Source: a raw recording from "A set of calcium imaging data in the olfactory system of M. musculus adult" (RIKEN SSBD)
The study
In vivo two-photon GCaMP imaging (Olympus FV1000) of the adult mouse olfactory system, from sensory neurons and their axon terminals to mitral/tufted cells. The collection was made to compare activity during nasal airflow (natural breathing, artificial sniffing or continuous flow) and during odors at several dilutions.

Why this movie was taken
It is one trial of many, with increased nasal airflow as the stimulus (rates unknown); the same record lists an amyl acetate trial. It films olfactory bulb glomeruli; the signal is inferred to come from mitral/tufted cell dendrites. GCaMP (variant not recorded) brightens when calcium rises. Artificial sniffing runs at an inferred one cycle per 0.6 s. Both panels show the same 417 x 24 µm strip, 0.66 µm per pixel. Top: fluorescence in gray. Bottom: dF/F against the 36-41 s mean; black no change, red +30%, yellow +80%, white +150% or more, blue -25%, cyan -50%. Frames are 0.105 s apart, each the mean of 3 scans, covering 36.0-63.9 s of a 70 s recording. Stimulus times are not recorded; onset near 43 s is only inferred from other sampled trials, and the end is unknown. Motion and bleaching are uncorrected, so drift or focus shifts can mimic signal changes.

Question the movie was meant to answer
Does calcium in these glomeruli change when nasal airflow is increased, and if so where, when and in which direction?

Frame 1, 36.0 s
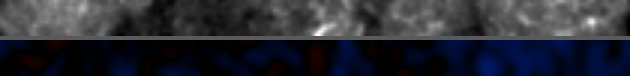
The strip crosses several olfactory bulb glomeruli, the rounded knots of neuropil where sensory neuron axons meet mitral and tufted cell dendrites. Four or so patches of GCaMP-bright neuropil are separated by darker gaps, probably glomerular borders with periglomerular cells or vessels, and the brightest streaks are probably thick dendrites or small somata. In other work, axons of neurons sharing one odorant receptor converge on a glomerulus and release glutamate onto these dendrites, while periglomerular and short-axon cells inhibit them. Many olfactory sensory neurons also respond to mechanical force, so airflow alone can drive glomeruli in time with sniffing. The trial asks whether stronger airflow raises dendritic calcium through such input, lowers it through inhibition, or does different things in neighbouring glomeruli.

For now the dendrites are near their resting calcium level: most of the strip lies close to its own 36-41 s mean, with only small, scattered deviations and no glomerulus strongly active. The large glomerulus at the end with the compact bright spot sits modestly and fairly uniformly below its mean. That could be a trough in sniff-coupled activity or a slight focus shift, which one frame cannot separate. Brightness itself mixes indicator expression with calcium, so bright neuropil need not be more active.

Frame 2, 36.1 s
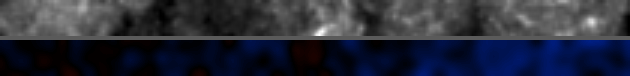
The dendrites stay near rest, and no glomerulus has begun to respond. The glomerulus with the compact bright spot slips a little further below its 36-41 s mean, from about 5% to 8%, and the shallow dip now also covers more of the neighbouring glomerulus, at about 5%. The rest of the strip keeps its small, scattered deviations.

A dip shared by two neighbours over 0.1 s could be calcium being pumped out of the dendrites between sniff-driven inputs, with GCaMP slowly releasing its calcium. Each drops by only 3-4 points, but the far glomerulus, averaged in the same way, stays at its mean, so random flicker alone is a poor explanation. A slight focus shift confined to this end of the strip could still dim adjacent neuropil together. If sniffing is responsible, the dip should reverse within a few frames and return about every 0.6 s, or roughly every six frames. Inhibition from increased airflow is an unlikely explanation, since the inferred onset is still about 7 s away.

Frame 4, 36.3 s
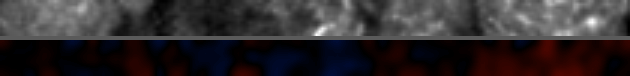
The dendrites of the glomerulus with the compact bright spot have swung from a shared trough to slightly above their 36-41 s mean in about 0.2 s, passing through near-baseline on the way. The neighbouring glomerulus loses its dip too but only returns to about its mean, while the rest of the strip keeps its patchy, small deviations.

This is the quick reversal expected if sniffing is responsible: a breath of air probably excites this glomerulus's sensory axons, whose glutamate depolarises the mitral/tufted dendrites and lets calcium in. The rise fills most of the end glomerulus and fades near the dark gap at its border, as expected if its dendrites share one set of sensory inputs. A focus shift remains possible, since the swing is small and the bright structures brighten along with the surrounding neuropil. One reversal is not a rhythm: sniff coupling predicts another trough near 36.7 s and a rise soon after. It would be baseline activity, well before the inferred airflow increase.

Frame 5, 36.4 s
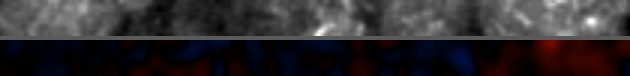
The dendrites of the end glomerulus hold their raised calcium for another 0.1 s, about 4% above the 36-41 s mean on average. The signal has strengthened in the part around and just inward of the compact bright spot, locally to about 15%, while the side toward the dark border gap has slipped back. Probably the sniff-driven input is near its peak, with calcium still entering some dendritic tufts as others begin to clear it. In other work, mitral and tufted tufts within one glomerulus can differ in timing, but a difference this small could be noise.

The neighbouring glomerulus does not share the rise and sits at or slightly below its mean. This favours glomerulus-specific input over a uniform focus shift. The new dip at the border is weak evidence of inhibition: baseline fluorescence there is low, so flicker or a slight sideways shift of the tissue could produce it. The trough predicted near 36.7 s remains the test of sniff coupling.

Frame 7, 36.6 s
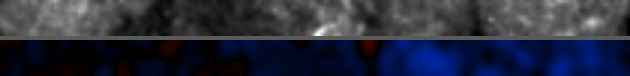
Calcium falls in the dendrites of both neighbouring glomeruli, and not in step. The neighbour goes first, dropping across most of its width by 36.5 s and deepening to about 11% below its 36-41 s mean, 16% at the lowest point. The end glomerulus only returns to about its mean at 36.5 s, then dips about 8% below it. The last note treated the dip at the border as probable flicker, but it may have been the start of this fall.

The trough arrives 0.5-0.6 s after the first, as sniff coupling predicted. Between breaths, sensory axons probably release less glutamate, so the dendrites pump calcium out; different input timing or local inhibition could explain the neighbour's lead. The far glomerulus stays near its mean, so any coupling is not uniform.

The compact bright spot dims with its surroundings, and breathing-locked movement would share this period. The tissue hardly moves sideways, but a small up-and-down movement cannot be excluded. Another rise near 36.9 s would support a rhythm, but not settle its cause.

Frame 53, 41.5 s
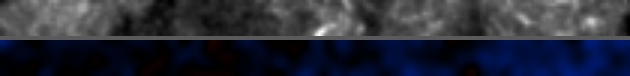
The dendrites of the end glomerulus and its neighbour are still cycling around the same resting calcium level almost 5 s later, with no sign of a lasting rise or fall. Breaths differ in strength: at 40.0 s the neighbour reached about 16% above its mean, its largest pulse so far. In the latest cycle both start below their mean. The neighbour begins to recover at 41.0 s, while much of the end glomerulus is still low. Both are raised at 41.1-41.2 s, near their means by 41.3 s and mostly below them again now.

A period of 0.60 s fits sniff-driven glutamate release. The neighbour's lead recurs, averaging about 0.05 s, or half a frame, which suggests that its sensory axons fire slightly earlier in each breath. The 36.4 s note's contrast between them now looks more like a difference in timing or strength than a lack of coupling.

The far glomerulus varies by under 1% with the rhythm, little enough for slight tissue movement to explain. The glomerulus with the thick bright streak has a rhythm of only 1-2% that lags the end glomerulus by about 0.15 s, too weak to separate slower input from movement. It also brightened briefly at 40.7 s, by about 7%, more strongly at the bright process along its edge. Uniform dimming explains these differences poorly. This looks like baseline, before the inferred airflow increase.

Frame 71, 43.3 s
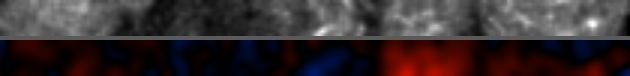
The neighbouring glomerulus starts its next pulse with the steepest rise so far: its dendrites go from about 3% below their mean at 43.2 s to about 13% above it in a single 0.1 s step, locally 25%. No earlier breath raised it by more than 12 points in one frame, although the pulse at 40.0 s reached a slightly greater height, so the level alone is not yet unusual. The previous pulse started at 42.8 s, peaked at only about 8% and was gone by 43.1 s, so calcium still clears between breaths. The end glomerulus was still low at 42.8 s, slightly raised at 42.9-43.0 s, and is only now climbing out of its next trough.

The pulse begins on the breath schedule, so stronger airflow probably recruits more mechanosensitive axons within an ordinary breath, or makes them fire more synchronously, and more glutamate reaches these dendrites. The timing fits the inferred onset, but one steep rise could be ordinary variation; higher peaks should repeat, with the next pulse due to start near 43.9 s.

The rise stops at the glomerulus's borders, while the thick-streak and far glomeruli stay near their means. That favours glomerulus-specific input, although breathing movement may contribute, since fine dendrites also look sharper.

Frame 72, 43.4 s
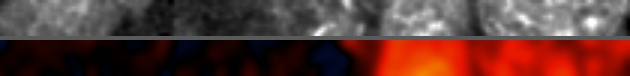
Calcium now surges in the dendrites of both responding glomeruli, beyond anything in the baseline cycles. The neighbour climbs from about 13% to 40% above its 36-41 s mean, and to 55% in one part. The end glomerulus, barely raised at 43.3 s, jumps to about 25%. The neighbour is still ahead, but the two climb almost together: interpolating between frames, they pass half of this pulse's height within about 0.03 s of each other.

Ordinary breath-to-breath variation now looks less likely. Increased airflow is probably driving more mechanosensitive axons to fire together, releasing enough glutamate to depolarise whole dendritic tufts. Voltage-gated calcium channels and NMDA receptors could both supply the calcium, but the movie cannot separate them.

A third structure joins in: the bright process at the edge of the thick-streak glomerulus starts to rise, to about 15%, a little later than the two glomeruli. It may be one cell's dendrite or a small soma. The far glomerulus and the rest of the thick-streak neuropil stay near their means, which argues against a strip-wide focus shift, though local movement could contribute. The rise now also reaches the gap beside the neighbour, perhaps through dendrites there or out-of-focus light. Whether calcium clears before the next breath will distinguish a larger pulse from a sustained response.

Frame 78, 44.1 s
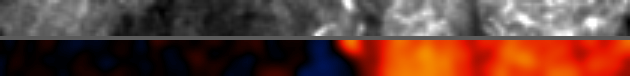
The responding glomeruli no longer clear their calcium between breaths, so a sustained rise now underlies the rhythm. The neighbour peaks at about 60-65% above its 36-41 s mean at 43.6-43.7 s, locally 75%, and the end glomerulus at about 50% at 43.7 s. They fall only to about 38% and 28% by 43.9-44.0 s. The neighbour is rising again by 44.0 s and the end glomerulus by 44.1 s, preserving the sequence and the roughly 0.6 s period.

Stronger airflow probably makes each breath deliver glutamate before the dendrites have pumped out the last calcium load; slow GCaMP unbinding would add to the summation.

The bright process at the thick-streak glomerulus's edge peaks at about 60% by 43.7-43.8 s, 0.1 s after the glomeruli, and eases only to about 45%. Its later peak and shallow trough suggest slower input or clearance. Beside the thick streak the neuropil dips by up to 10% locally. The whole strip shifts sideways by roughly 0.1 µm at this time, which next to so bright an edge is enough to produce most of that dip, so it is weak evidence of lateral inhibition. The same shift would account for well under 10% in the process. The far glomerulus remains near its mean.

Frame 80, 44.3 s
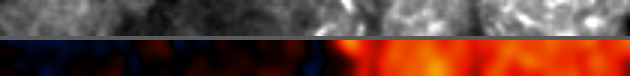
The second large breath-linked pulse crests and begins to turn over, on top of calcium that has not cleared. The neighbour's dendrites reach about 55% above their 36-41 s mean at 44.2 s, locally 67%, then ease to about 46%. The end glomerulus is still at its crest, about 40% at both times, so its lag behind the neighbour shows again at the turn.

Neither glomerulus exceeds its previous peak. Calcium entry and clearance may be approaching balance, perhaps because sensory axons adapt or release less glutamate, or because periglomerular inhibition grows; two pulses cannot decide.

The process at the edge of the thick-streak glomerulus turns upward, from about 45% to just over 50%, while the neighbour falls, so it too follows the breath, but later. The dip in the adjoining neuropil shrinks to a small remnant, as slight tissue movement or fading inhibition would allow. The far glomerulus stays within about 1% of its mean, so the airflow response remains confined to certain structures.

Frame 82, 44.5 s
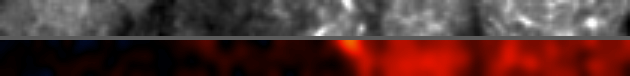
Calcium is clearing from the dendrites of both responding glomeruli after the second large pulse, and it falls further than after the first. The neighbour drops from about 46% to 34% above its 36-41 s mean at 44.4 s, then to about 24%. The end glomerulus falls from 40% to 29% and then 18%, with no patch back at its mean.

The previous troughs held near 38% and 28%, so calcium is still carried over from breath to breath, but the carried-over load is already shrinking. Sensory axons are probably releasing less glutamate as they adapt, or periglomerular inhibition is curbing release and dendritic excitation while calcium is pumped out. Both have support in odor experiments: prolonged odor weakens glomerular responses mainly through adaptation in the nose (PMC4585128), and blocking excitatory transmission within the bulb lessens the fading of glutamate input over repeated inhalations (PMC8578712).

The process at the thick-streak glomerulus's edge has only just peaked, near 55% at 44.4 s, and eases to about 45%, consistent with slower input or clearance. The far glomerulus is at its mean. A weaker rise near 44.6 s would support adaptation or inhibition.

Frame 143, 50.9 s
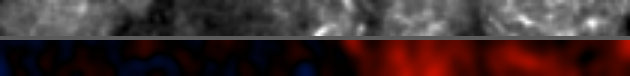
The large response has faded breath by breath, and the dendrites of both responding glomeruli now clear nearly all their calcium between breaths again. From 43.7 to 46.6 s successive pulses peak at about 64, 55, 38, 34, 29 and 22% above the 36-41 s mean in the neighbour and 49, 41, 33, 32, 26 and 18% in the end glomerulus. The troughs sink with them, reaching about 6% and 3% by 46.9 s. After that the decline nearly stops. In the latest cycle both return to their means at 50.5 s, and the neighbour then peaks near 22% and the end glomerulus near 15% at 50.8 s.

This is a decay over about 3 s to a low plateau. Through it the breath rhythm kept nearly its baseline size, somewhat larger in the neighbour, so most of what came and went was a raised level beneath the breaths. Sensory axons may have adapted to continuing airflow, or inhibition may limit their glutamate release. A reduced airflow is possible too, because its end is unknown, but it should have cut the rhythm as well.

The process at the thick-streak glomerulus's edge fell from about 45% to 10-15% by 46.5 s, so its slower response has largely cleared too. The far glomerulus shows no change; the remaining thick-streak neuropil sits a few percent low, within the reach of slight tissue movement. The return close to baseline also argues against a permanent focus shift at onset.

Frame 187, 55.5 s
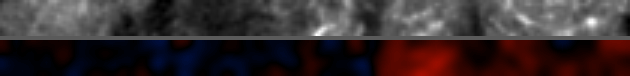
The two responding glomeruli have now diverged: the neighbour's dendrites still hold a small calcium elevation, while those of the end glomerulus are back to cycling around rest. The neighbour keeps a level about 10% above its 36-41 s mean throughout, peaking at about 19% at 55.0 s and falling only to about 3% at 55.3 s. In baseline it dipped below its mean in each breath. The end glomerulus peaks near 8% and falls about 5% below its mean. The neighbour still leads slightly; by 55.4 s it is recovering while the end glomerulus is still low.

Probably the neighbour's sensory axons adapt less to continuing airflow, or inhibition restrains the end glomerulus more. If airflow has already ended, the neighbour may simply be recovering more slowly, or its baseline has drifted.

The process at the thick-streak glomerulus's edge is near its mean. That glomerulus's own neuropil brightens briefly at 52.4 s, by about 8% for 0.3 s, and then faintly at 55.2-55.3 s, resembling its transient at 40.7 s, so it can be active without following the airflow response. The far glomerulus stays within about 1% of its mean, which leaves little room for general bleaching.

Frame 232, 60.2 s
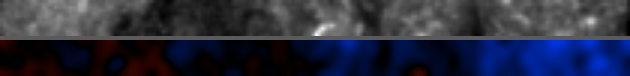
The dendrites of both responding glomeruli have gone abruptly from elevated or resting calcium to below their pre-stimulus level. The breath at 55.5 s is the last to lift them; from about 55.6 s calcium falls for roughly 1 s, and by 56.5 s the neighbour averages about 7% and the end glomerulus about 12% below their 36-41 s means. The level is flat from then on. In the latest cycle the end glomerulus stays about 10-15% below, least so at 59.8 s and most at 60.0-60.1 s, while the neighbour swings from about 11% to 3% below and again recovers first, at 60.2 s. The rhythm survives at just over half its baseline size.

Probably the increased airflow ended near 55.5 s, about 12 s after the surge, leaving adapted sensory axons releasing less glutamate per breath. In the odor trial from this strip the far glomerulus's response also ends at about this time, which supports a common stimulus end. Lingering inhibition or hyperpolarisation of the dendrites could add to the undershoot, which is deepest where the response had faded sooner.

The far glomerulus stays at its mean, and bleaching would not drop within 1 s, so bleaching explains this poorly. The process at the thick-streak glomerulus's edge also sinks to about 10% below its mean, so a local change of focus remains possible.

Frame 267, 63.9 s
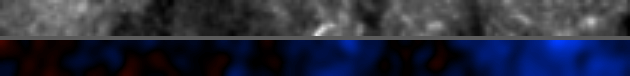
The dendrites have settled into the lower-calcium state, with little sign of recovery after almost 4 s. The end glomerulus stays about 10-17% below its 36-41 s mean all cycle, shallowest near 63.4 s and deepest at 63.7-63.8 s. The neighbour slips from its mean to about 10% below at 63.6-63.7 s, then recovers by 63.8-63.9 s, still ahead; averaged over breaths it has crept up slightly, while the end glomerulus has not.

Sensory axons probably still release glutamate with each breath, but less than before the stimulus, through adaptation or lingering inhibition. The rhythm remains only a little over half its baseline size, as weaker input would predict. The level is steady, so continuing bleaching explains it poorly. The neuropil and process beside the thick streak also stay about 10% low at every phase, and a small change in depth there and in the end glomerulus could explain part of the offset.

The firmer result is earlier: around 43.3 s, calcium rose strongly in these two glomeruli and one process, then largely faded by 47 s. The far glomerulus never clearly responded. Increased airflow probably drove that selective, transient excitation, but unrecorded stimulus times leave its link and the later undershoot unproven.

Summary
Sensory axons probably release glutamate onto mitral/tufted dendrites with each breath, and during the surge calcium enters faster than it is cleared. From 36.0 to about 43 s, two adjacent glomeruli cycled weakly around rest every 0.60 s, the neighbour slightly ahead of the end glomerulus. At 43.3-43.4 s their dendrites surged, peaking at 43.6-43.7 s at about 60-65% above the 36-41 s mean in the neighbour and 50% in the end glomerulus. Calcium failed to clear fully between breaths. The pulses then shrank breath by breath, and by about 47 s troughs were back near rest. Most of the change was in the level beneath the breaths; the rhythm itself kept nearly its baseline size. Axonal adaptation or growing inhibition probably explains this fading. From 47 to 55.5 s the neighbour held about 10% above rest while the end glomerulus drifted back to it. A process at the thick-streak glomerulus's edge rose about 60%, slightly later, while the far glomerulus stayed near rest. From about 55.6 s both glomeruli fell within 1 s, to about 7% (neighbour) and 12% (end) below rest, with their rhythm cut to just over half, and largely stayed there.

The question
Partly. Calcium changed clearly: it rose in two adjacent glomeruli and one nearby process, beginning at 43.3-43.4 s, far beyond the earlier cycles. The response was selective, with the far glomerulus unresponsive, although in the odor trial from the same strip that glomerulus rises, so it can respond. The strong phase faded gradually over about 3 s to modest pulses. The later decrease, from about 55.6 s to the end, is real as a signal change, but its cause is less secure. Its abruptness, the weaker rhythm and the similar end of the odor response in the other trial fit the stimulus switching off near 55.5 s; bleaching fits poorly, and a local focus change could add to it. The timing fits increased airflow, but the stimulus times are unrecorded and this is one trial, so the movie cannot prove that airflow was the cause.

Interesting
1. The neighbour leads by about 0.03-0.05 s at rest, during the response and afterwards. Its axons may have a lower mechanical threshold or meet airflow earlier in the nose. Fairly sure of the lead, which recurs over many breaths, but it is less than one frame. Faster line scans aligned to recorded airflow, across several flow rates, would test it.

2. Both glomeruli drop abruptly below rest near 55.6 s, about 12 s after onset, and the breath rhythm shrinks. Airflow may have stopped, exposing adapted axons or lingering inhibition. Moderately confident that the stimulus ended then, less so about the mechanism of the undershoot. A calcium-insensitive second fluorophore, logged valve times and varied stimulus durations would test it.

3. The process at the thick-streak glomerulus's edge peaks about 0.1 s after the glomeruli and follows the breath with shallow troughs. It may belong to a cell with slower input or clearance, such as a periglomerular cell. Fairly sure of the rise and delay. The dip of up to 10% beside it needs no inhibition, because a sideways shift of about 0.1-0.2 µm would produce much of it. Cell-type-specific GCaMP and motion correction would test both.

